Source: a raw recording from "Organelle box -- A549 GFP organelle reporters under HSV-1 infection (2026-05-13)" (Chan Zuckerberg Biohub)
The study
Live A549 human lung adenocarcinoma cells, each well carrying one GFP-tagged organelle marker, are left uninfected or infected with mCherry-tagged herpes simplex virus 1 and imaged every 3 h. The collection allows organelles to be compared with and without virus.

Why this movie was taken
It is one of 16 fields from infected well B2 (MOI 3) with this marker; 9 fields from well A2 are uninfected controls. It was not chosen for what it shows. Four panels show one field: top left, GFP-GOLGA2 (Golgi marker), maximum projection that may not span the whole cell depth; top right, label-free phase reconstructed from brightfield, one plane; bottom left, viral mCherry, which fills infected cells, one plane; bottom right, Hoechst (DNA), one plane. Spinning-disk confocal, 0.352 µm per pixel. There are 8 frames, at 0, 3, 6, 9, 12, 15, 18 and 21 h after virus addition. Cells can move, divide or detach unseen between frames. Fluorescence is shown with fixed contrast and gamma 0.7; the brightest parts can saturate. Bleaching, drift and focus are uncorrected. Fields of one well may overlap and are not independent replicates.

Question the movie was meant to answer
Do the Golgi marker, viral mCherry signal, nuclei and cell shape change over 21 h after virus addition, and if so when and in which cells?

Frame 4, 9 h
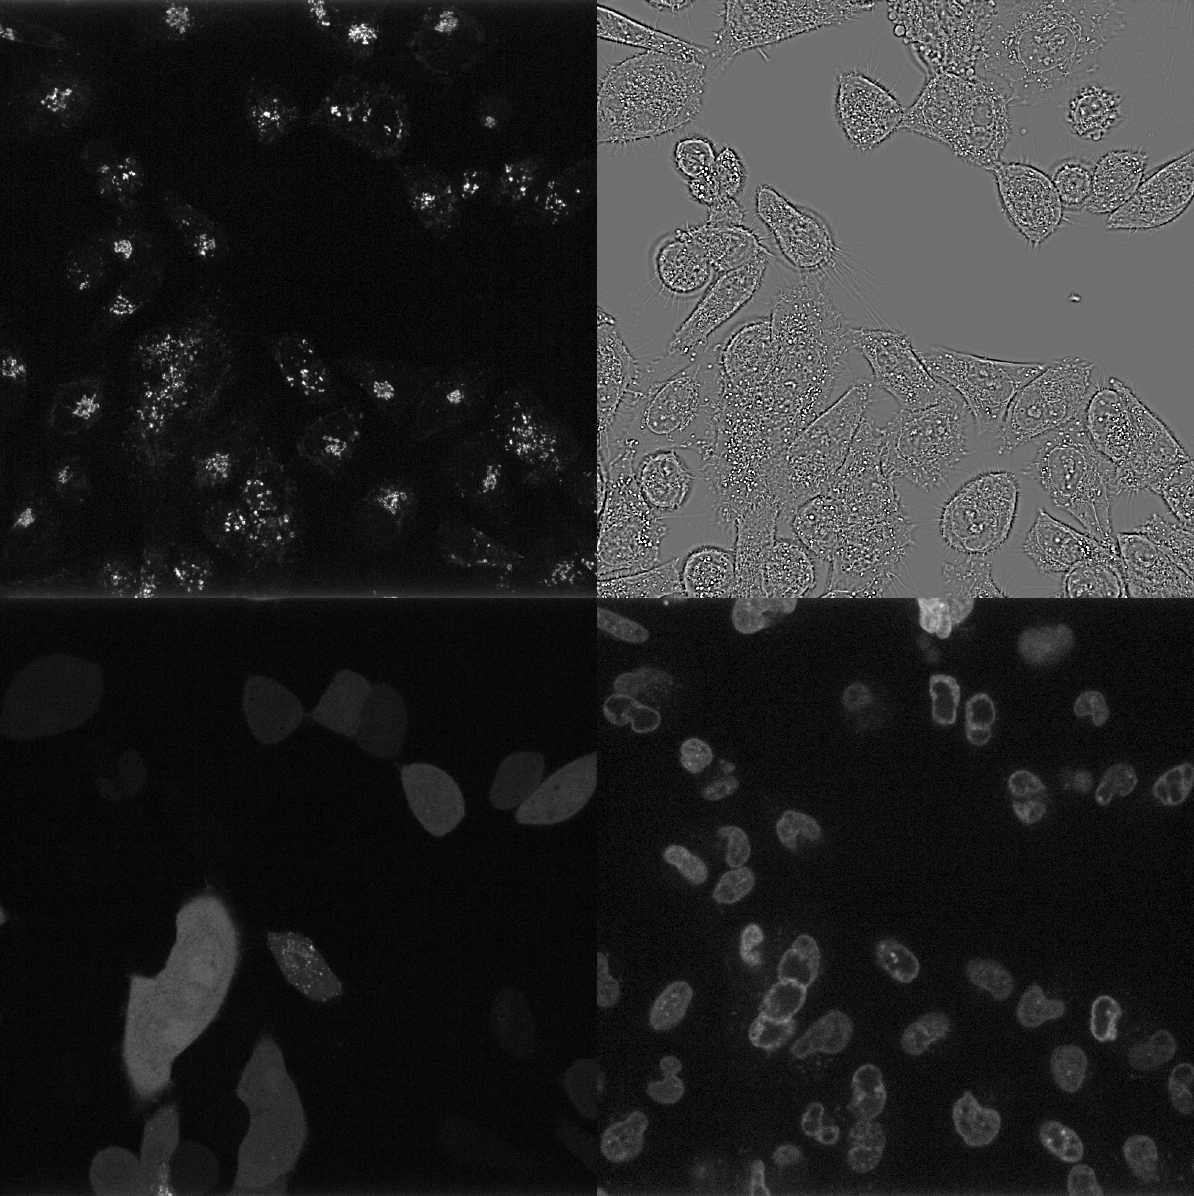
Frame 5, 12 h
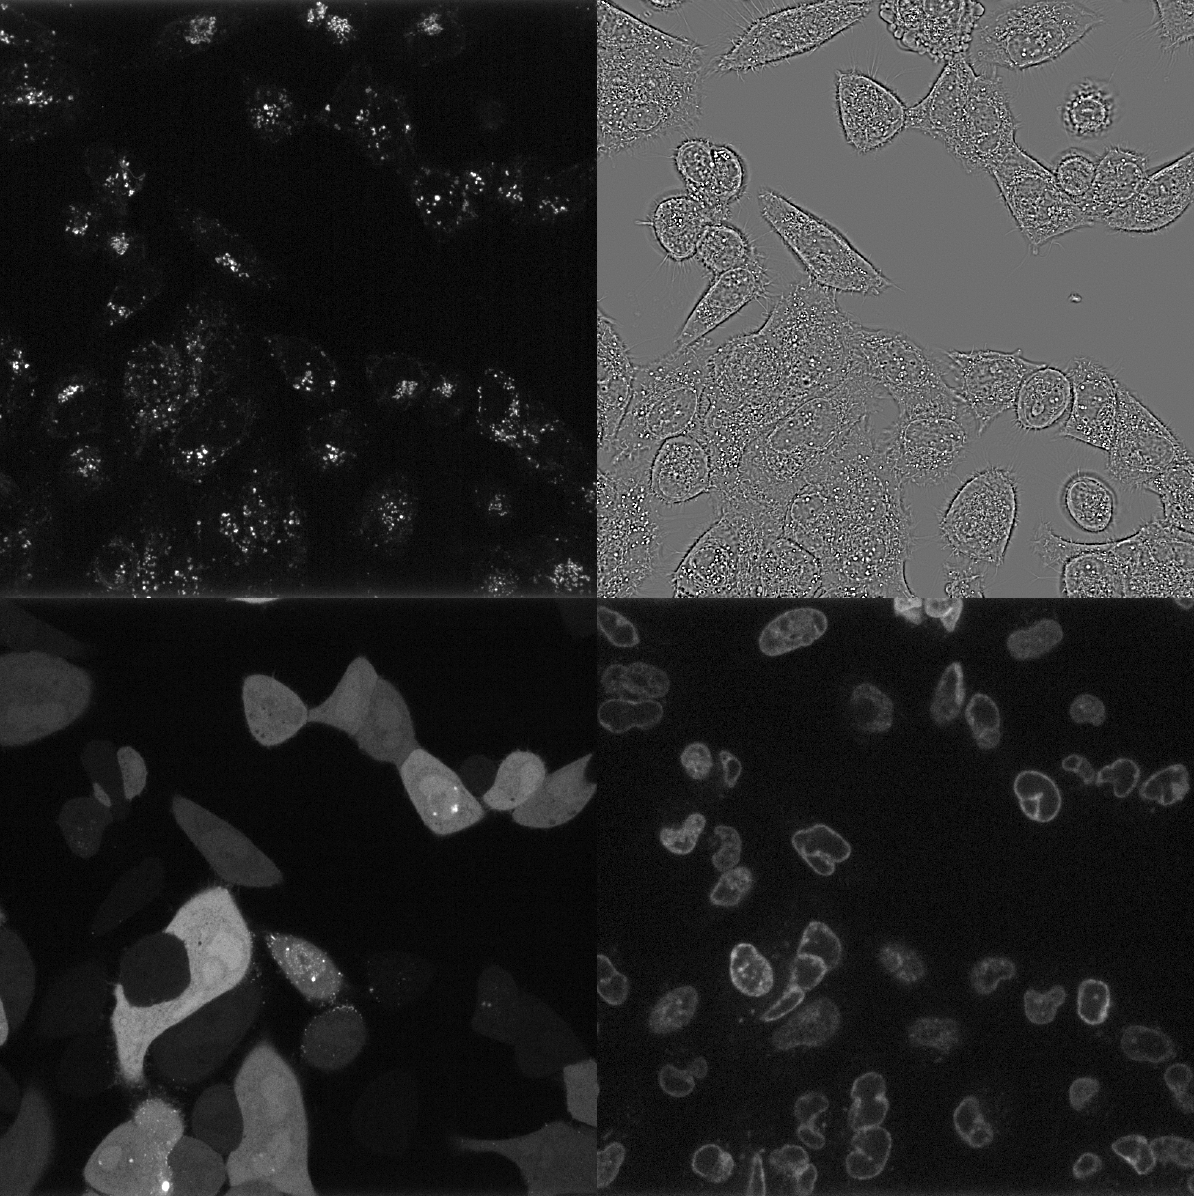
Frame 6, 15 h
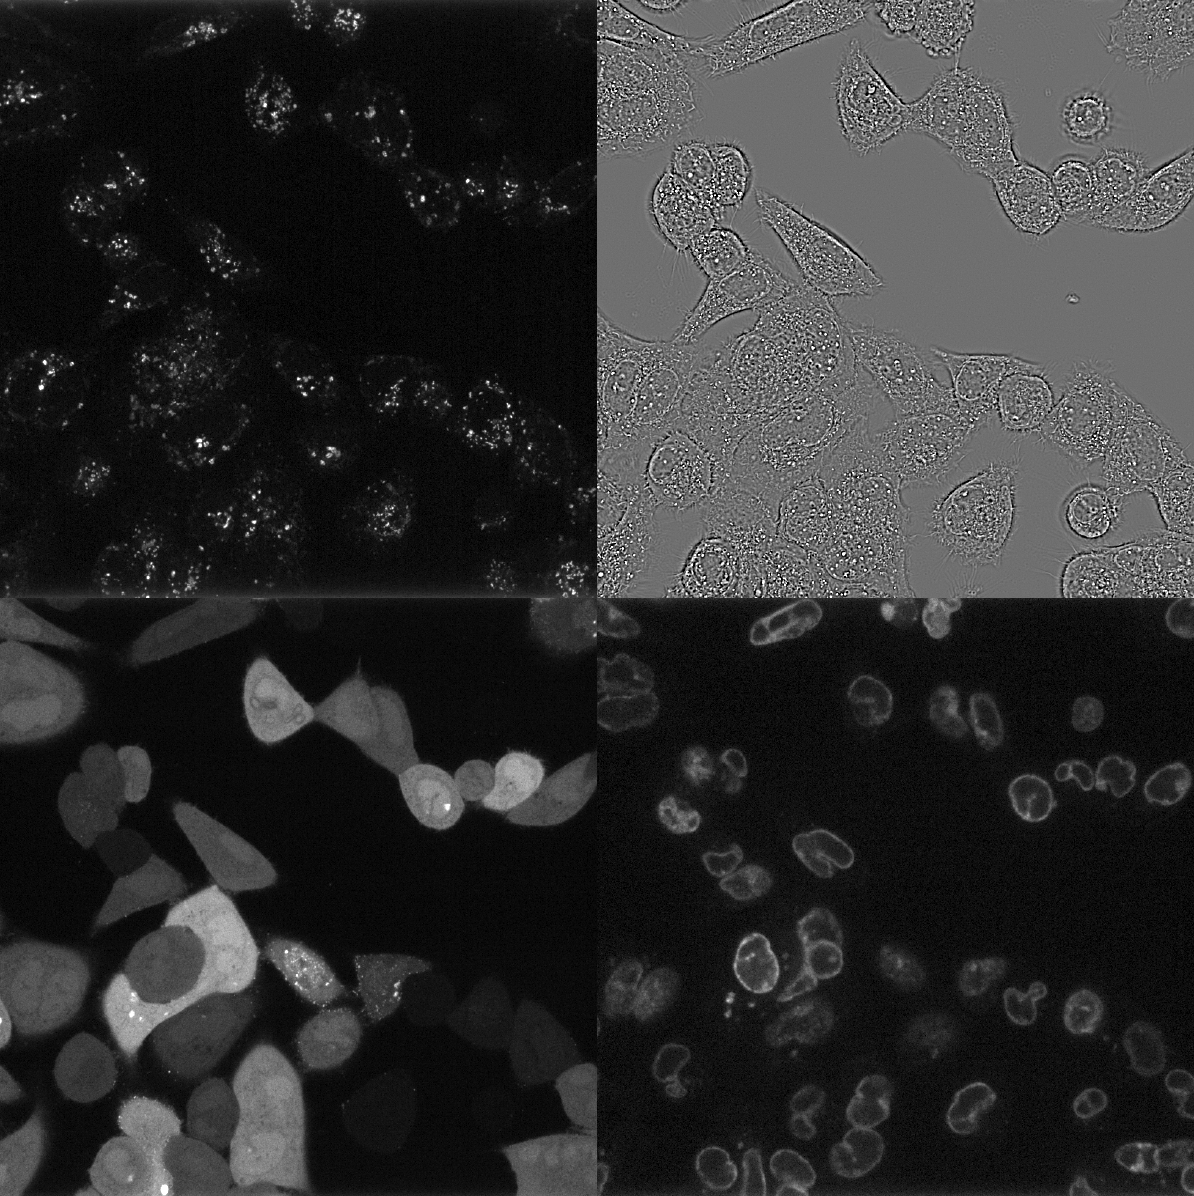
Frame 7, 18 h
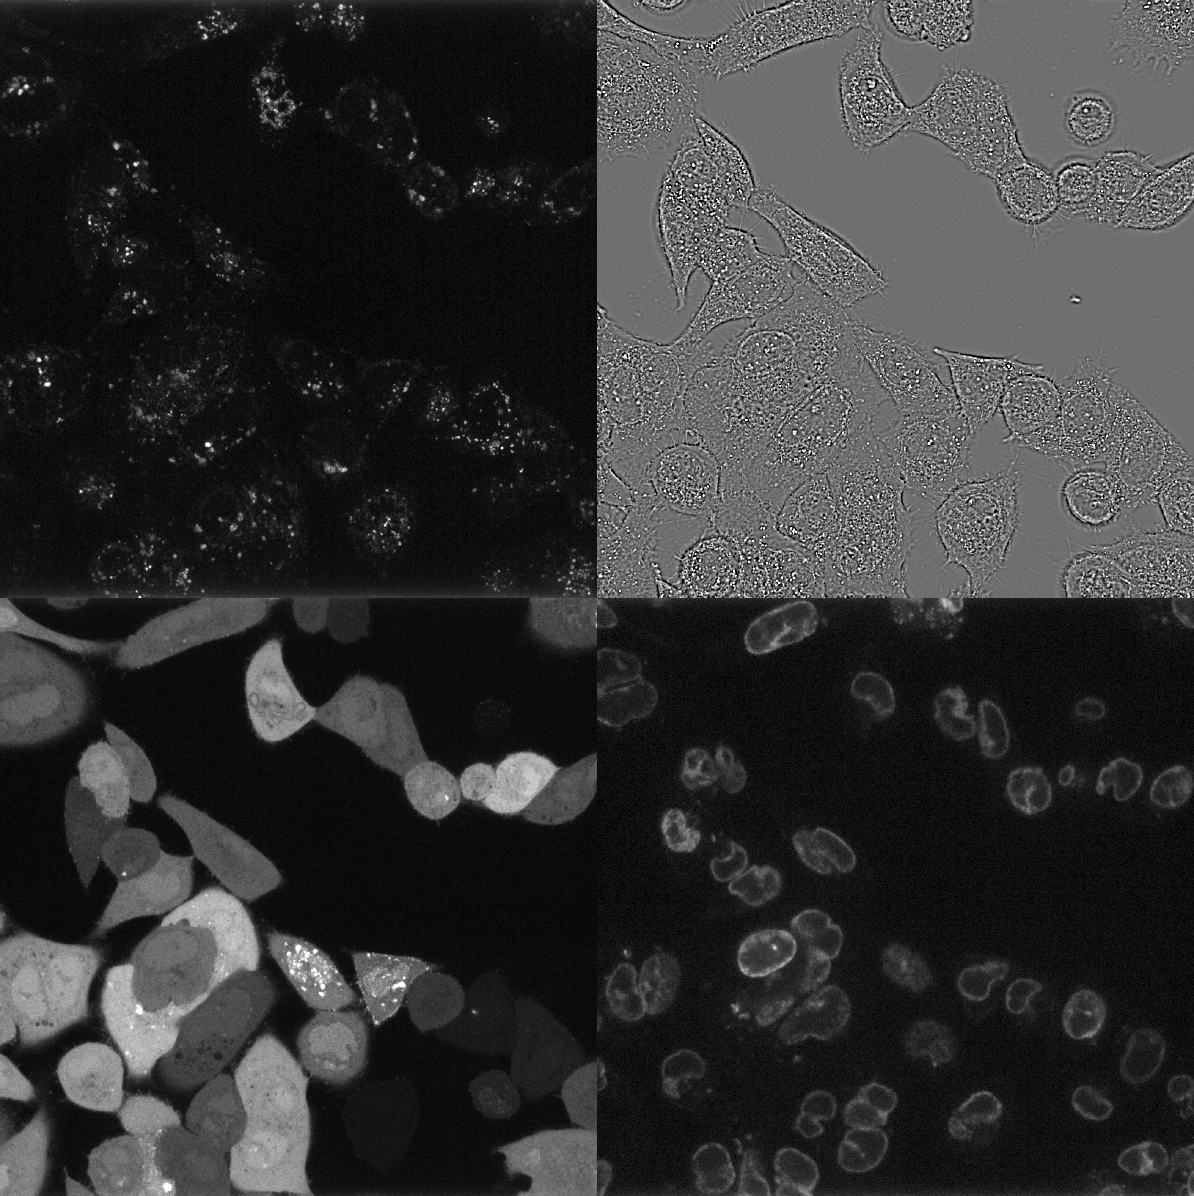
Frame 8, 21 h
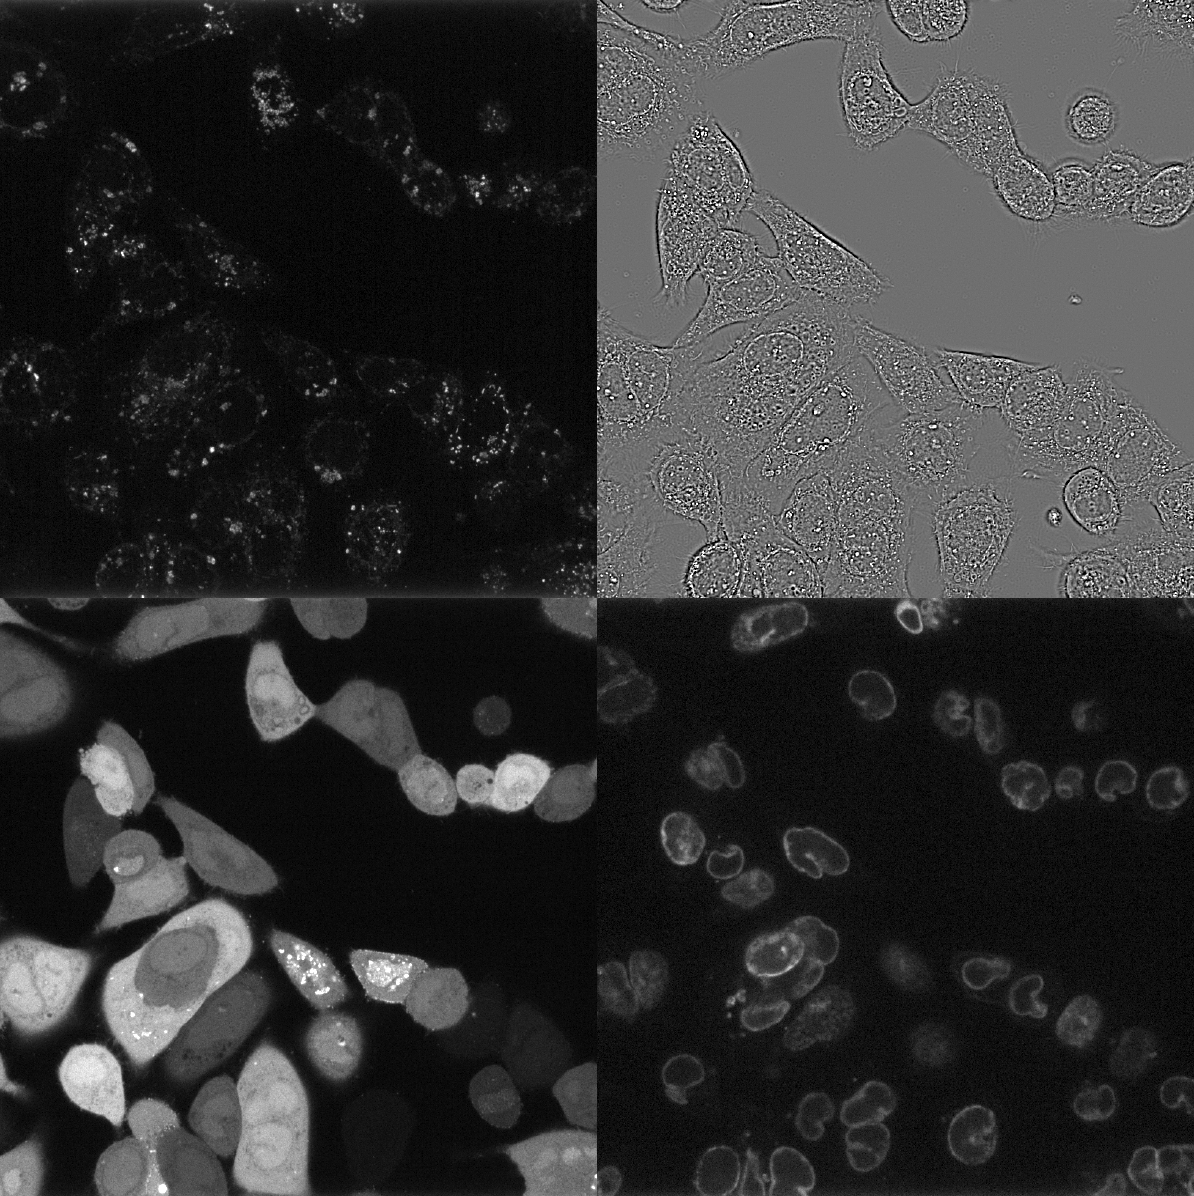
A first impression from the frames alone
MCherry puncta appear in adjacent cells in sequence, with specks at a recipient's edge before bulk signal. Seen: one cell is punctate from 9 h. At 12 h specks line the edge of the round cell below it, and faint specks lie where the pointed neighbour sits. At 15 h that neighbour has puncta with little diffuse signal, and by 18-21 h it is densely punctate and bright. Most cells of similar or higher expression stay diffuse, so puncta do not simply follow reporter amount. Inference: local transfer of reporter-bearing vesicles, debris or virus, or neighbours sharing an aggregation-prone state or viral variant. Direction of transfer is a guess.

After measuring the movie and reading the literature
Spotty virus signal often appears beside spotty cells
In four fields of one herpes-infected well, 6 of 15 cells that began to glow within about 32 µm of an already spotty cell became spotty, against 7 of 63 elsewhere; this is a suggestive neighbour effect, but no virus was seen passing and about half of the newly spotty cells had no spotty neighbour.

The tests that would show transfer (marked recipients, fast 3D imaging, virus sequencing, a second well) cannot be run on these files. What follows is a real pattern with an untested cause.

Seen: a spindle-shaped cell is dotted with viral mCherry when it first lights at 9 h, and its pointed neighbour has specks at 12 h and is densely dotted by 18-21 h. Two uninfected fields have no such spots. Two parts of the first reading fail. The pointed cell's faint bulk signal is already present with its specks at 12 h, and the round cell with specks on its edge is already expressing and stays essentially diffuse. The sequence is two cells, with order unresolved at 3 h spacing.

Many dots overlap the nucleus: 78% of the pointed cell's bright pixels at 21 h, although at 12-15 h most of its spots lay outside. Fluorescent capsid protein VP26 makes similar nuclear aggregates (PMC3432071), but the record does not name the fusion, so this identity is inferred.

Do dots appear beside dots? Of 78 cells that lit up after 9 h, 8 of 11 within 28 µm of a dotted cell became dotted, against 8 of 67 elsewhere, and 8/11 against 2/42 when all had some glowing neighbour. I then made the score stricter. With three marginal cells scored as not dotted it is 6/15 within 32 µm against 7/63, p 0.016; requiring dots in two frames gives 3/11 against 3/67, p 0.04. The direction was the same in every version run, but counts are small and B2_14 supplies half of the curated near cases.

Measurements against: static clustering of dotted cells is near chance; 7 of 13 newly dotted cells had no dotted cell nearby; an earlier test gave 0/3 against 3/26; B2_11 shows 1/4 against 4/18. Nine of 73 expressing nuclei at 9 h were already dotted, mostly far apart. The onset test was devised after looking.

Local spread of virus is my best guess, at about 45%. HSV-1 particles gathering at contacts and infecting a neighbour hours later has been filmed (PMC10883806), so spread itself is not new. What may be new is that a neighbour's reporter pattern follows the earlier cell's; a viral variant would do that, but shared host state, stage, or overlap between cells could too. mCherry is one plane, so projection did not create the dots, but missed depth and overlap can distort counts. The claim covers four fields of one well only.

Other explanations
1) Chance, marginal calls, spill-over from overlapping cells, or a test chosen after looking (20%). For: the effect falls to p 0.016-0.04 under stricter scoring. Against: present with nuclear-core spots alone (6/11 vs 8/67).
2) Shared host state, crowding or sister cells (15%). For: needs no transfer. Against: little static clustering, and onset cells beside diffuse neighbours gave 2/42. Not excluded.
3) Stage or timing: the reporter looks punctate only at some stage of infection (10%). For: foci change with time and often are not sustained. Not tested separately.
4) Uptake of vesicles, debris or lysosomal mCherry (8%). For: specks at cell edges and in dark cells; most spots in the pointed cell at 12-15 h are outside the nucleus. Against: 78% of its bright pixels lie within the nuclear outline at 21 h, though one plane cannot exclude material above or below the nucleus. LAMP1 staining is the missing test.
5) Bleed-through or display artefact (under 2%): uninfected fields are blank.
Within local spread, a puncta-prone viral variant and ordinary spread at another dose or stage cannot be told apart.

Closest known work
Nearest: PMC10883806 (opened, passages). Live HSV-1 particles gather at cell contacts; a bolus passed to an uninfected cell at about 14 hpi, which replicated about 4 h later. Same: specks at a neighbour's edge, then expression. Differs: known gM/VP26 labels, faster imaging, transfer actually seen. Local spread is thus already known.
PMC3432071 (opened, passages): fluorescent VP26 makes nuclear aggregates in a fraction of cells, depending on tag, cell type and time; GFP-VP26 particles reached a neighbour's nucleus (caption and text of Fig. 3E suggest a match). Differs: fixed cells, known tag.
PMC5977239 (opened, passages): VP26 fusions can aggregate and some constructs reverted to non-fluorescent virus. No neighbour analysis in the passages read.
PMC7948757 (opened, passages): staging of HSV-1 infection with tagged viruses. No neighbour analysis in the passages read.
PMC9431706, PMC5138200 (not opened; search results only): few genomes initiate per cell.
Left as possibly new: only the suggestion that a neighbour's punctate or diffuse pattern follows that of the earlier cell. Ten searches did not find this test.

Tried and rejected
Static join-counts of punctate nuclei, per field and pooled: mostly chance. Punctate cells at 9 h were 1/17, 3/15, 4/20 and 1/21 of expressing nuclei and, in the stricter count of a check, at least 142 px apart or the only one, so puncta form without a punctate neighbour; this meets part of the first reader's own refutation. First late-cell test 0/3 vs 3/26. The 6/10 vs 2/45 version was replaced by the de-duplicated onset list. Automatic rim mask for the round cell was cut by its crop and replaced by a hand-placed circle. Early-frame registration was unreliable. My first draft's statement that nuclear foci exceed what specks could supply was not measured and is withdrawn. Projection or averaging: mCherry is a single plane, not a projection, so projection cannot create the puncta; but one plane misses spots out of focus, can place overlying material in the nucleus, and makes punctate cells look intermittent. The GFP projection was not used for the claim. 8-bit, gamma and size reduction affect spot counts, not the blank controls. 3 h gaps hide order.

